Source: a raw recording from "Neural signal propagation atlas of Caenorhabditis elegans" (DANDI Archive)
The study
The authors stimulate single head neurons of immobilized, awake C. elegans one at a time with a cell-sized two-photon spot, usually about every 30 s, while imaging calcium across the head, to map how activity passes between neurons and compare this with the anatomical wiring.

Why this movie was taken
It is an excerpt from one of many recordings collected for the atlas, not chosen for what it shows. Worm 70 is an L4 larva, wild-type background (AML462), with nuclear GCaMP6s (brighter = more calcium) and the light-activated actuator GUR-3/PRDX-2 throughout its neurons. Left: fluorescence; small spots are neuronal nuclei, much larger blobs are probably not neurons. Right: dF/F against the first 8 s, orange up, blue down, saturating at ±60%, each frame averaged with the one before. Pulses: ADLR at 7.5-8.0 s (62% from left, 51% from top of each panel); an unidentified neuron at 50.6-51.1 s (43%, 55%). A ring marks the aim from 3 s before each pulse, red during it. The baseline includes the first pulse. Each frame is a maximum projection of about 25 planes, so depth is lost; 2 volumes/s, 0-59.03 s. No motion or bleaching correction: movement gives paired orange and blue edges, and a flash only during a pulse may be laser artefact. Scale not recorded.

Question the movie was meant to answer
Does calcium change in the targeted neuron or in other neurons around each pulse, and if so where, when and in which direction?

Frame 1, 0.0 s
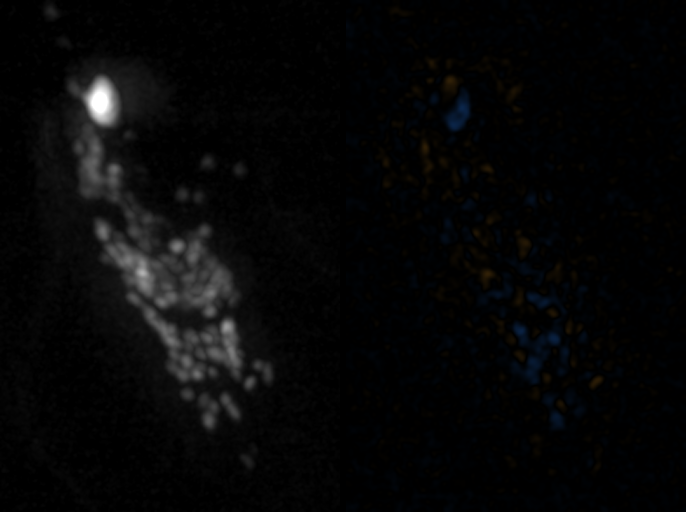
This is the brain of a larval worm at rest before the first pulse. Neurons throughout the head carry GCaMP6s in their nuclei, where the signal follows cytoplasmic calcium with some delay. The dense mass around ADLR is probably the ganglia behind the nerve ring. The dark gap beside it would then be the ring neuropil, where neurites meet but no nuclei lie, and the cluster beyond the gap would be the anterior ganglion. The very bright, oversized body at the opposite end is probably not a neuron.

In other work, ADL is an amphid sensory neuron that detects repellents and pheromones and drives avoidance. Here light will activate it through GUR-3/PRDX-2, bypassing its cilium. Depolarisation should open calcium channels, and activity could then spread through chemical synapses, gap junctions or neuropeptides, raising or lowering calcium in partners.

For now, the neurons sit near their 8-s average, with only faint, patchy departures. Several nuclei in the presumed anterior ganglion read slightly low, which could be spontaneous lower calcium or slight displacement. The large body's paired gain and loss at its edges shows that some tissue shift is present. No response can be claimed yet.

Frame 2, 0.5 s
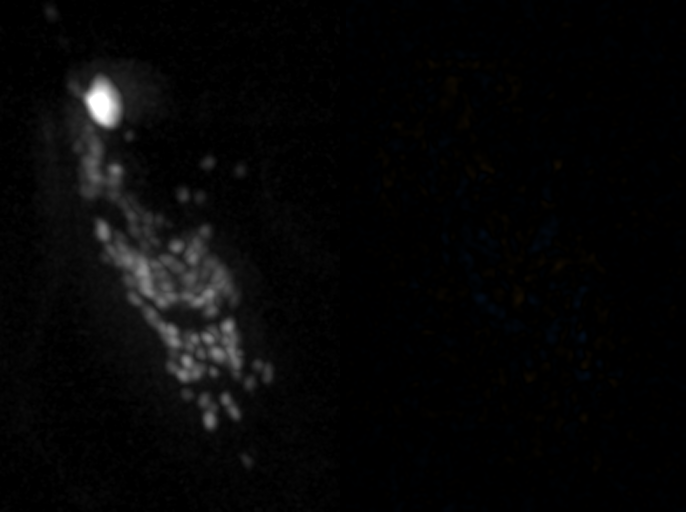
The network stays at rest, and no neuron has begun a calcium transient. The low readings in the presumed anterior ganglion have almost vanished within half a second, along with the edge signal on the large, probably non-neuronal body. Those nuclei also look crisper, and the large body sits slightly differently.

Such a simultaneous return, shared by many neurons and a non-neuronal structure, fits the tissue settling a little relative to the imaging planes better than many cells raising calcium together. The earlier suggestion of spontaneously lower calcium there is therefore weakened, though averaging with the previous frame also softens any brief change.

The faint traces that remain among the ganglia are thin and mixed in sign, and none fills a nucleus persistently. ADLR has not been stimulated yet and shows no distinct change, so this is a quiet starting point for judging its response.

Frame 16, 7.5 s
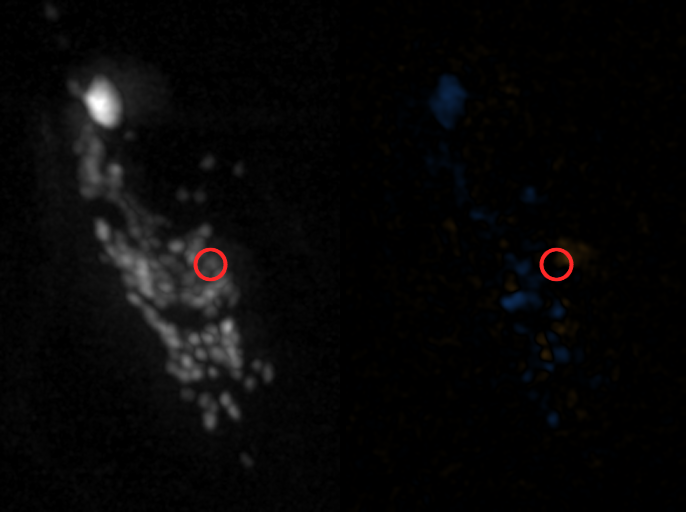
ADLR's light stimulation is just beginning, but its nucleus shows no clear calcium rise yet. That is not surprising: GUR-3/PRDX-2 must first depolarise the cell, and calcium must then reach the slow nuclear GCaMP6s. A faint, diffuse gain lies just beyond the target, on the outer flank of the ganglion. It fills no distinct nucleus and coincides with the pulse, so laser artefact or displaced tissue is as likely as early activity.

Many neurons on both sides of the presumed neuropil dim together, most strongly a small group near the gap, but so does the large, probably non-neuronal body. This shared drop argues for a tissue or focus shift more than synaptic inhibition, perhaps a small twitch. Before the pulse, the same structures brightened together and settled back within seconds, which supports the movement reading. The group near the gap could hold a real decrease, but only if it outlasts the shift. No propagation from ADLR can be claimed.

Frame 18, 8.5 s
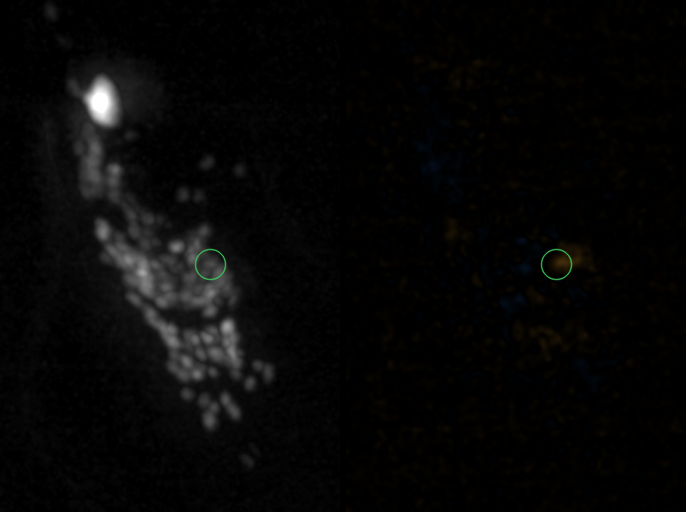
ADLR is now starting to respond: with the light just off, its nucleus is already about a quarter brighter than in the seconds before the pulse. The gain beside it strengthened during the pulse and lingers in the change map, but only because each frame is averaged with the one before. In the unaveraged fluorescence the flank has fallen back to its resting level, as a flash confined to the pulse would, while a compact gain remains centred on ADLR itself. The diffuse flank signal is therefore probably laser artefact, and the small gain in ADLR probably the first calcium driven by GUR-3/PRDX-2. It should persist or grow as more calcium reaches the nucleus.

Neurons across the head are returning toward baseline together with the large, probably non-neuronal body, which supports a brief tissue shift. The dim group near the gap has mostly recovered too, weakening the case for inhibition there. Faint, curved gains in the presumed anterior ganglion outline nuclei rather than fill them, so they do not show activity spreading from ADLR.

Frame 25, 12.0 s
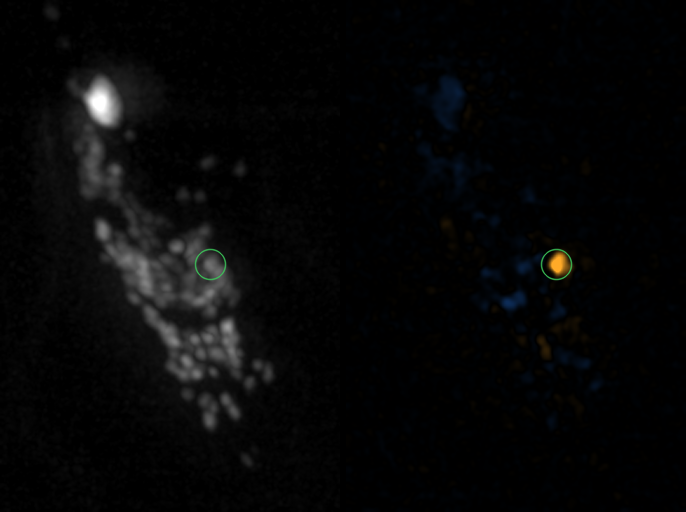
ADLR has responded: its nuclear fluorescence has more than doubled four seconds after the light went off, and the rise is already levelling off. It climbs fastest between 9.5 and 10 s, and the compact, nucleus-sized spot reaches the +60% display ceiling by about 10.5 s. The diffuse flank signal is gone by 8.5-9 s, so this growth cannot be laser artefact, and a spot fixed in place with no matching loss is not displacement. The climb over about three seconds probably combines GUR-3/PRDX-2 signalling that outlasts the light, continued calcium entry, and delayed nuclear reporting.

No other neuron shows a comparable rise. Gains in the presumed anterior ganglion change place and shape between moments, as shifting nuclei would. The small group near the gap has dimmed again, and more persistently, so I dismissed a real decrease there too readily. Inhibition remains possible, but the large, probably non-neuronal body is dimming too, so drift could explain it; general bleaching could not, because the head as a whole keeps its brightness.

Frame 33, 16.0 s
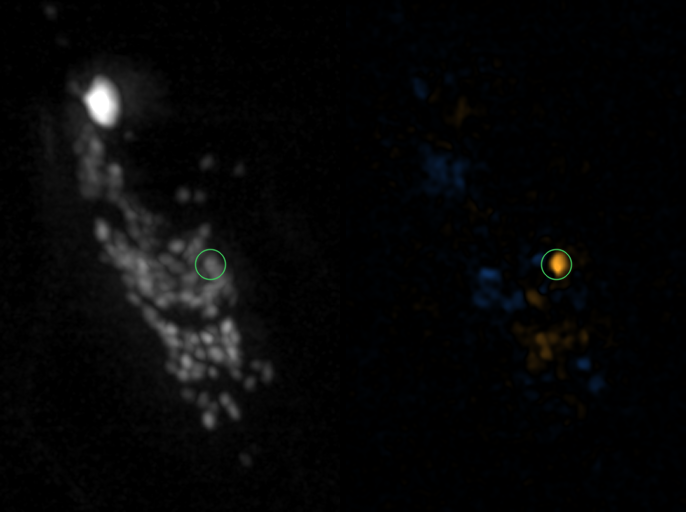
ADLR has held its calcium high for several seconds and is now starting to recover. Its nucleus stays at the +60% ceiling through 14.5 s, then the strongly raised area shrinks by 16 s, eight seconds after the light ended. The ceiling hides a plateau that the fluorescence itself puts at roughly two to two and a half times the pre-pulse level from about 11 to 14.5 s. The slow fall probably combines fading GUR-3/PRDX-2 drive, calcium pumping and buffering, and slow release from GCaMP6s.

No other neuron shows a comparable transient. Several presumed anterior-ganglion neurons read modestly higher, more broadly than before, but the gain keeps changing shape and follows the swings of the large, probably non-neuronal body, so weak downstream excitation cannot be separated from movement.

Neurons near the gap stay low, as does a cluster beside the large body, while that body itself swings between gain and loss. Summed over the whole group near the gap, the fluorescence has fallen by about 15-20%, so the loss is not just nuclei trading places sideways, and it began while ADLR was rising. Inhibition by ADLR is possible, but a change in depth or unrelated activity could also lower this group.

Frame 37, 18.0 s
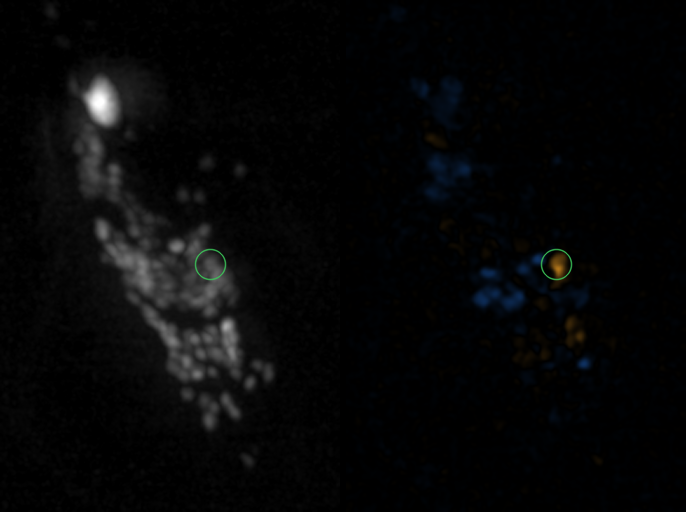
ADLR is now recovering: its nuclear calcium has come off the +60% ceiling and sits clearly above baseline ten seconds after the light ended. The decline is not smooth. The largest drop comes around 17 s, just as the anterior-ganglion gains break up and the large, probably non-neuronal body swings from gain to loss. A small focus shift therefore probably steepened that step. The slower fall to 18 s fits calcium clearance as GUR-3/PRDX-2 drive fades. A weak loss now borders ADLR on its inner side, so slight displacement may contribute, but it is too small to account for the rise.

Most of the anterior-ganglion gain has faded, arguing against sustained downstream excitation. A modest gain in one or two nuclei at its flank persists from 17 s and is worth following. Neurons near the gap have dimmed further and held a steadier pattern since 17 s, which makes a real decrease somewhat more plausible. The same shift could have produced it, so inhibition by ADLR remains unproven.

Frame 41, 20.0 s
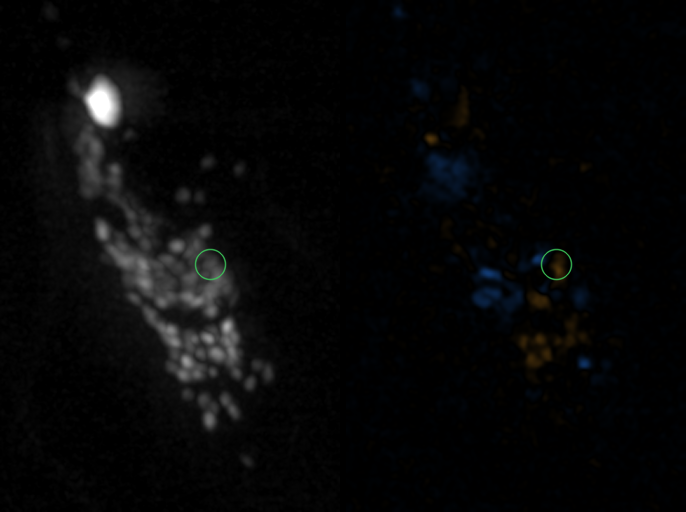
ADLR keeps clearing calcium. Its nuclear signal fades steadily to a weak remnant by 20 s, twelve seconds after the light ended, as expected if GUR-3/PRDX-2 drive is waning while pumps restore resting calcium. At 19 s the large, probably non-neuronal body swings from loss back to partial gain and the anterior-ganglion gains return, yet ADLR does not rebound. Displacement therefore probably explains less of its earlier drop than I suggested at 18 s.

Those anterior-ganglion gains reappear within half a second, spread over several nuclei, and the flank gain I was following merges into them. A compact gain beside the gap appears in the same step. It fills a nucleus-sized spot and persists, but its timing makes a shift likelier than delayed excitation by ADLR.

Neurons near the gap stay low despite that swing, though the pattern loosens on one side. The group as a whole is about a fifth dimmer than before the pulse while the rest of the head is not, so neither general bleaching nor a sideways shift accounts for it well. A real calcium decrease is the likelier reading, though a local change in depth remains possible.

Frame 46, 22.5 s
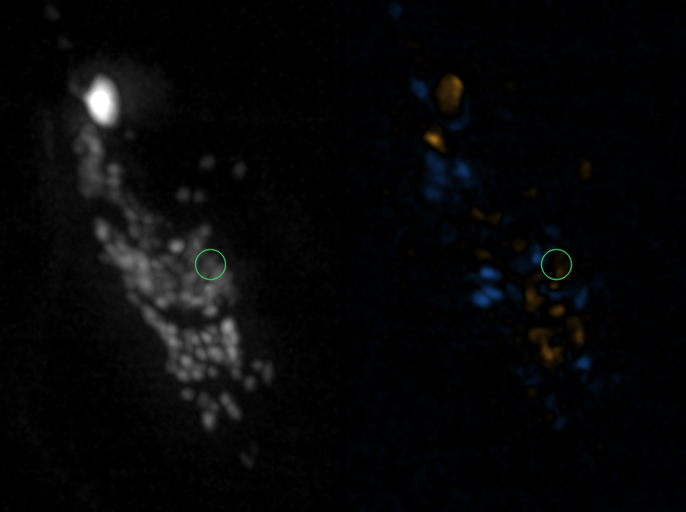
ADLR has nearly returned to its resting calcium. The steady remnant of its response fades to a faint trace on one side of the nucleus by 22.5 s, about 14.5 s after the light ended. This slow tail fits continued calcium removal plus the lag of nuclear GCaMP6s, and the trace is now too weak to tell from displacement.

The compact gain beside the gap breaks up and changes shape within a second or two, supporting my view that it was a shift rather than delayed excitation. Gains in the presumed anterior ganglion also rearrange. The large, probably non-neuronal body loses its gain by 21.5 s, then regains it with a dim rim, as a focus change would produce.

Near the gap, the decrease now centres on two nucleus-sized spots that barely change through these swings, and the whole group has lost roughly a quarter of its fluorescence. That favours a real local calcium drop more, but its cause is unknown. A small spot beside the large body has strengthened to about half as bright again, more than a small sideways shift beside dimming tissue would give, so its calcium may be rising slowly.

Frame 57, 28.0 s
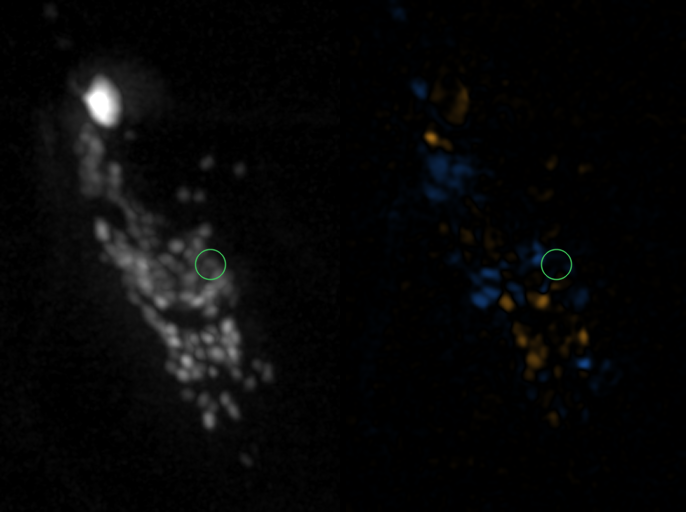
ADLR has finished its response and is back at resting calcium. Its last trace fades between 24.5 and 26 s, about 17-18 s after the light ended, and does not return. The whole transient thus rose over about three to four seconds and cleared over roughly ten, with no sign of a second rise.

Elsewhere, the presumed anterior-ganglion neurons and the compact spots beside the gap brighten at 25-26 s, nearly vanish by 27 s and return at 28 s. The large, probably non-neuronal body swings in much the same sequence. Such repeated coupling points to tissue movement, possibly small muscle contractions, rather than activity spreading from ADLR.

The two low nuclei near the gap persist through every swing, as does the dim cluster near the large body. The small spot between that cluster and the body also stays high, even at 24.5 s when the body dims, and does not follow the focus swings. It climbed gradually from about 16 s to some 80% above its early level near 24-27 s, too large and too slow for the small tissue shifts seen here, so a real calcium rise there is the likelier reading, although a lasting change in depth cannot be ruled out.

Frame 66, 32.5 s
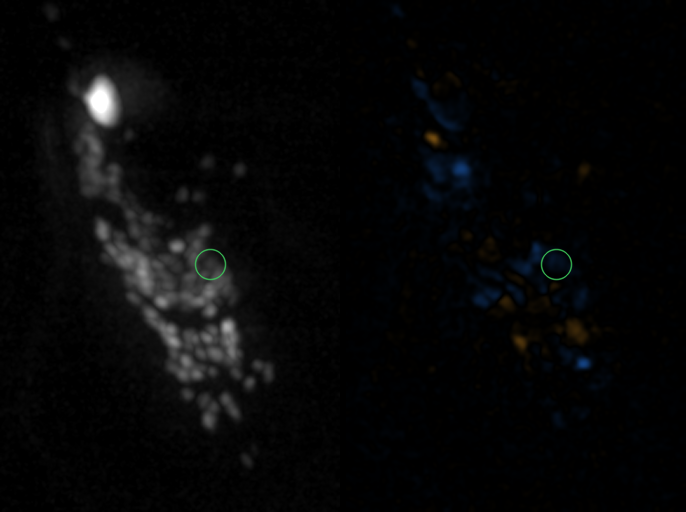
ADLR stays at rest, with no second calcium rise up to 24.5 s after its light pulse. Its nucleus now reads slightly below its pre-pulse level, only a little more than the tissue around it, so slow drift or mild local bleaching could explain this as well as calcium undershoot.

The pair of low nuclei near the gap loses strength after 30 s, and the pattern breaks into thin alternating bands. The bands look like nuclei shifted against the baseline, but beneath them the group's total fluorescence is climbing back, from about a quarter below the pre-pulse level at 23 s to about a tenth below. That points to neurons recovering calcium after a temporary decrease, with some movement superimposed.

In the dim cluster near the large body, the loss concentrates into one nucleus-sized spot by 29 s and stays there while the body swings between gain and loss. One neuron has probably lowered its calcium. Its fluorescence was already falling by about 10-11 s and has kept falling, so a link to ADLR's pulse cannot be dismissed on timing, though a slow spontaneous decline that began near the same time would look alike. The small high spot nearby also persists. Anterior-ganglion gains still come and go, so no spread of excitation from ADLR is evident.

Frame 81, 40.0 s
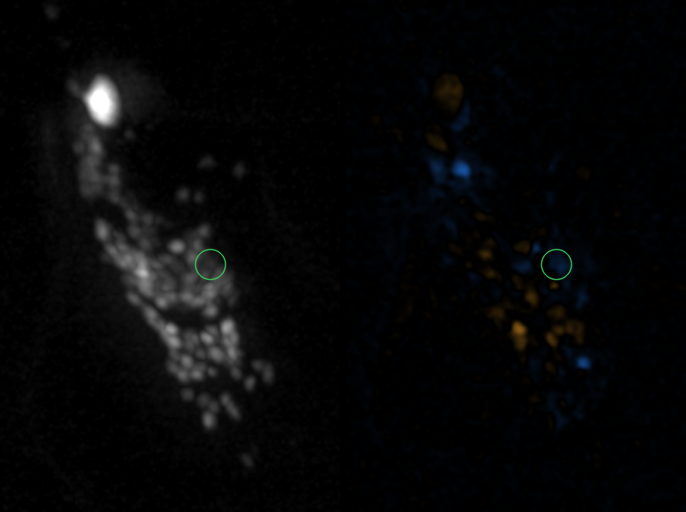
ADLR remains at rest 32 s after its light ended, with no second calcium rise. Its deficit has deepened to about a fifth below its own pre-pulse level, while the tissue around it has lost less than a tenth. General bleaching and a baseline that includes the pulse therefore explain it poorly. Local focus drift, bleaching of this cell by its own pulse, or calcium undershoot could do so.

The low patches near the gap have gone by 35-36 s, and small gains replace many of them on both sides of the presumed neuropil. The group's total fluorescence has returned to its pre-pulse level over about ten seconds and does not follow the quick swings of the large, probably non-neuronal body. A temporary calcium decrease that has now ended is therefore likelier than slow sideways movement. Whether ADLR caused it is unknown: the dip deepened during and after ADLR's transient and outlasted it.

The small high spot beside the body weakens gradually rather than with the body's swings, as a slow calcium transient decaying would. The single low nucleus in the nearby cluster and another on the anterior ganglion's flank stay low. One compact anterior-ganglion gain also persists, though its strength varies. Real, slow calcium changes are possible in these cells, but nothing ties them firmly to ADLR.

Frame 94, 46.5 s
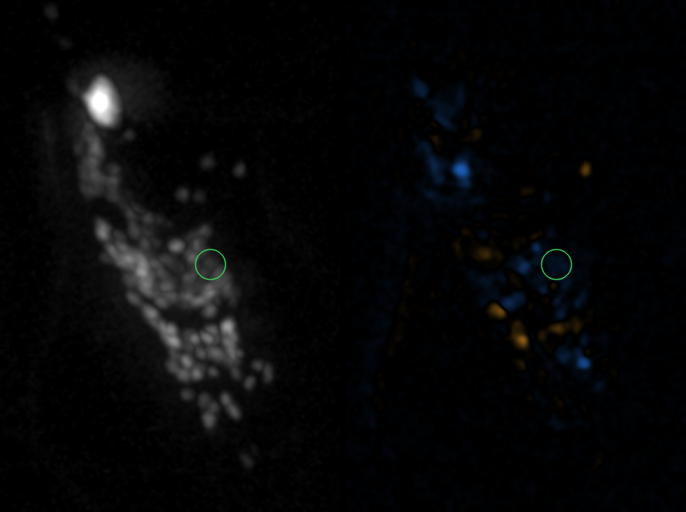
ADLR stays at rest, with no second calcium rise 38.5 s after its light ended. Its deficit of about a fifth persists while the large, probably non-neuronal body swings repeatedly between gain and loss, so those quick movements do not explain it well. Slow drift, bleaching of this cell or calcium undershoot remain possible.

Low patches between ADLR and the gap return mainly when that body dims, and one beside the gap lies against a compact gain. This pairing fits nuclei shifting together better than renewed inhibition. The small high spot beside the body has faded almost to its early level, ending a rise and fall of nearly thirty seconds that suits a slow calcium transient, though its cause is unknown.

One isolated nucleus, well apart from the ganglia, has gained unevenly since 41 s and is brightest now. No close neighbour could be sliding into its place, so calcium may be rising, though its dip at 45.5 s leaves focus change possible. The single low nucleus near the large body remains low. Around the next target, weak mixed changes make an uncertain starting point.

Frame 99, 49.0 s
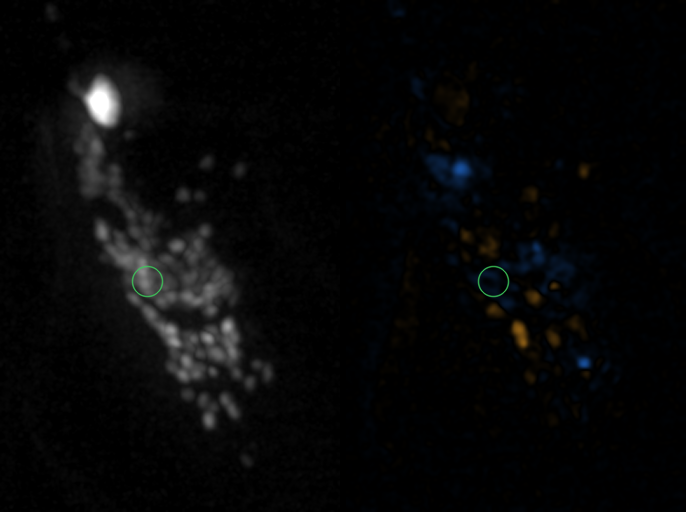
The network is still between stimulations. The next, unidentified neuron has been targeted but not yet lit, and it shows no calcium transient: its area is slightly below its early level, with a loss and a gain along its borders that change shape as displaced nuclei would. Any response will have to stand out from that flicker.

ADLR stays at rest. Its deficit now merges with low readings in neighbouring neurons, and these persist at 49 s although the large, probably non-neuronal body has swung back to gain. A deficit partly shared this way points to slow local drift or bleaching, but ADLR has lost more than the tissue around it, so calcium undershoot or bleaching by its own pulse may add to it.

The isolated nucleus fades at 47.5-48 s and only partly recovers, so I now think its earlier gain was more likely focus change than rising calcium. The elongated anterior-ganglion gain persists and varies in strength. It brightens with the body just now, so movement may modulate it. The two low nuclei, near the body and on the anterior ganglion's flank, remain low, which suits a lasting local change of unknown cause.

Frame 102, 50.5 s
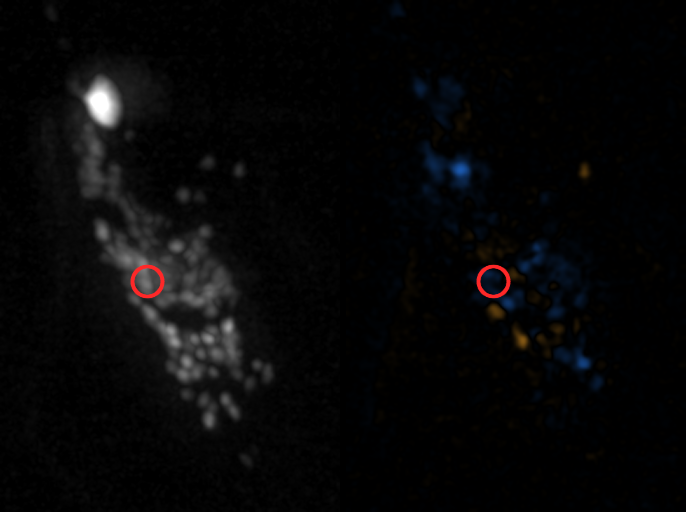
The second targeted neuron is only now receiving light, and its nucleus shows no calcium rise yet. As with ADLR, GUR-3/PRDX-2 signalling and the slow nuclear reporter should delay any response, so this says nothing yet about whether the cell will respond. The target stays slightly low. A small gain appears at its inner border as the light comes on, but it is no larger than earlier flicker. The gain just anterior to the target faded and returned before the light, so the pulse did not cause it.

Just before the pulse, the large, probably non-neuronal body swings from gain to loss while low patches spread around ADLR and anterior-ganglion gains shrink. This fits tissue movement rather than network inhibition. The isolated nucleus nearly loses its gain and regains it within about a second, too fast for typical nuclear GCaMP6s decay, which further favours focus change there. The two steady low nuclei persist, giving no sign of a pulse-related change.

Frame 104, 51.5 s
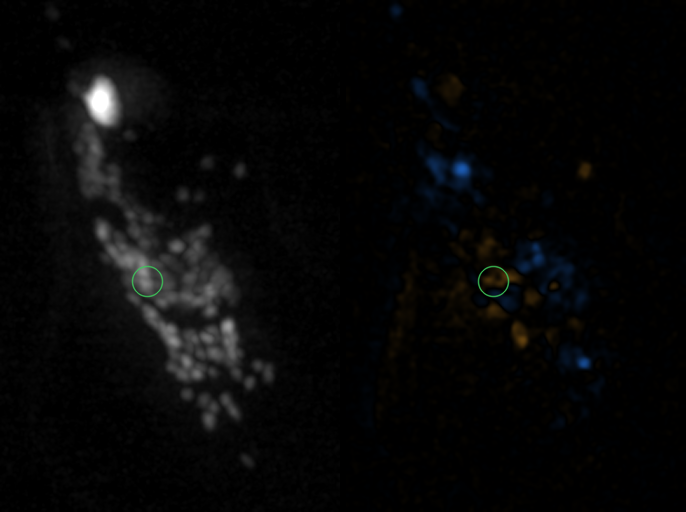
The second targeted neuron may be starting to respond, but no calcium rise can yet be credited to it. Its nucleus brightens while lit, and its area turns from slightly low to a modest, uneven gain that is still present just after the light ends. A diffuse gain also appears during the pulse on the head's outer flank, where no nuclei stand out, much as it did with ADLR. This suggests laser artefact, and averaging would carry such a flash into the present moment. Calcium entry driven by GUR-3/PRDX-2 could be hidden beneath it; it should persist or grow once the flash drops out.

The large, probably non-neuronal body swings back to partial gain, so tissue movement may also contribute. Gains beside the target partly predate the light, and another nucleus brightens only momentarily, giving no evidence of spread. Neurons around ADLR stay low despite this swing, so focus movement alone explains that less well than I suggested at 50.5 s.

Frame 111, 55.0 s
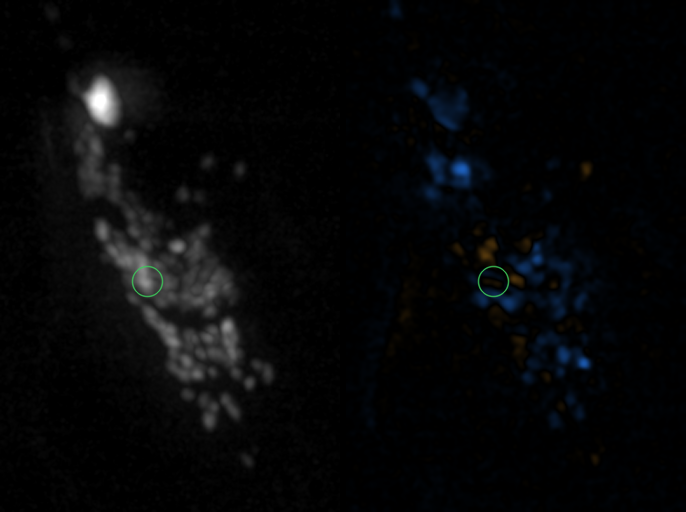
The second targeted neuron is probably beginning a slow calcium rise four seconds after its light ended. Its modest gain collapses by 52 s with the diffuse signal around it, as a flash would once it leaves the average. Since then the nucleus at the aim has brightened step by step, and it is now about a quarter brighter than just before the pulse. Against the early baseline this appears only as a thin streak beside a loss, because this neighbourhood had since dimmed and rearranged. Compared with its own level before the light, the gain is a compact spot with no loss to match, so displacement explains it poorly. It is far weaker and slower than ADLR's response, which had more than doubled the signal by this delay, perhaps because the cell expresses less GUR-3/PRDX-2 or the spot only partly hit it. Neurons here have drifted by as much unprompted, so it still needs to persist.

Just beyond the target, toward the large, probably non-neuronal body, a few nuclei regain signal from 54 s. Delayed excitation is possible, but by 55 s the large body and many presumed anterior-ganglion neurons have dimmed together, so movement is hard to separate.

The faint strip on the head's outer flank returns without light, so I was wrong to credit it wholly to the laser. ADLR stays at rest, and the two low nuclei remain low.

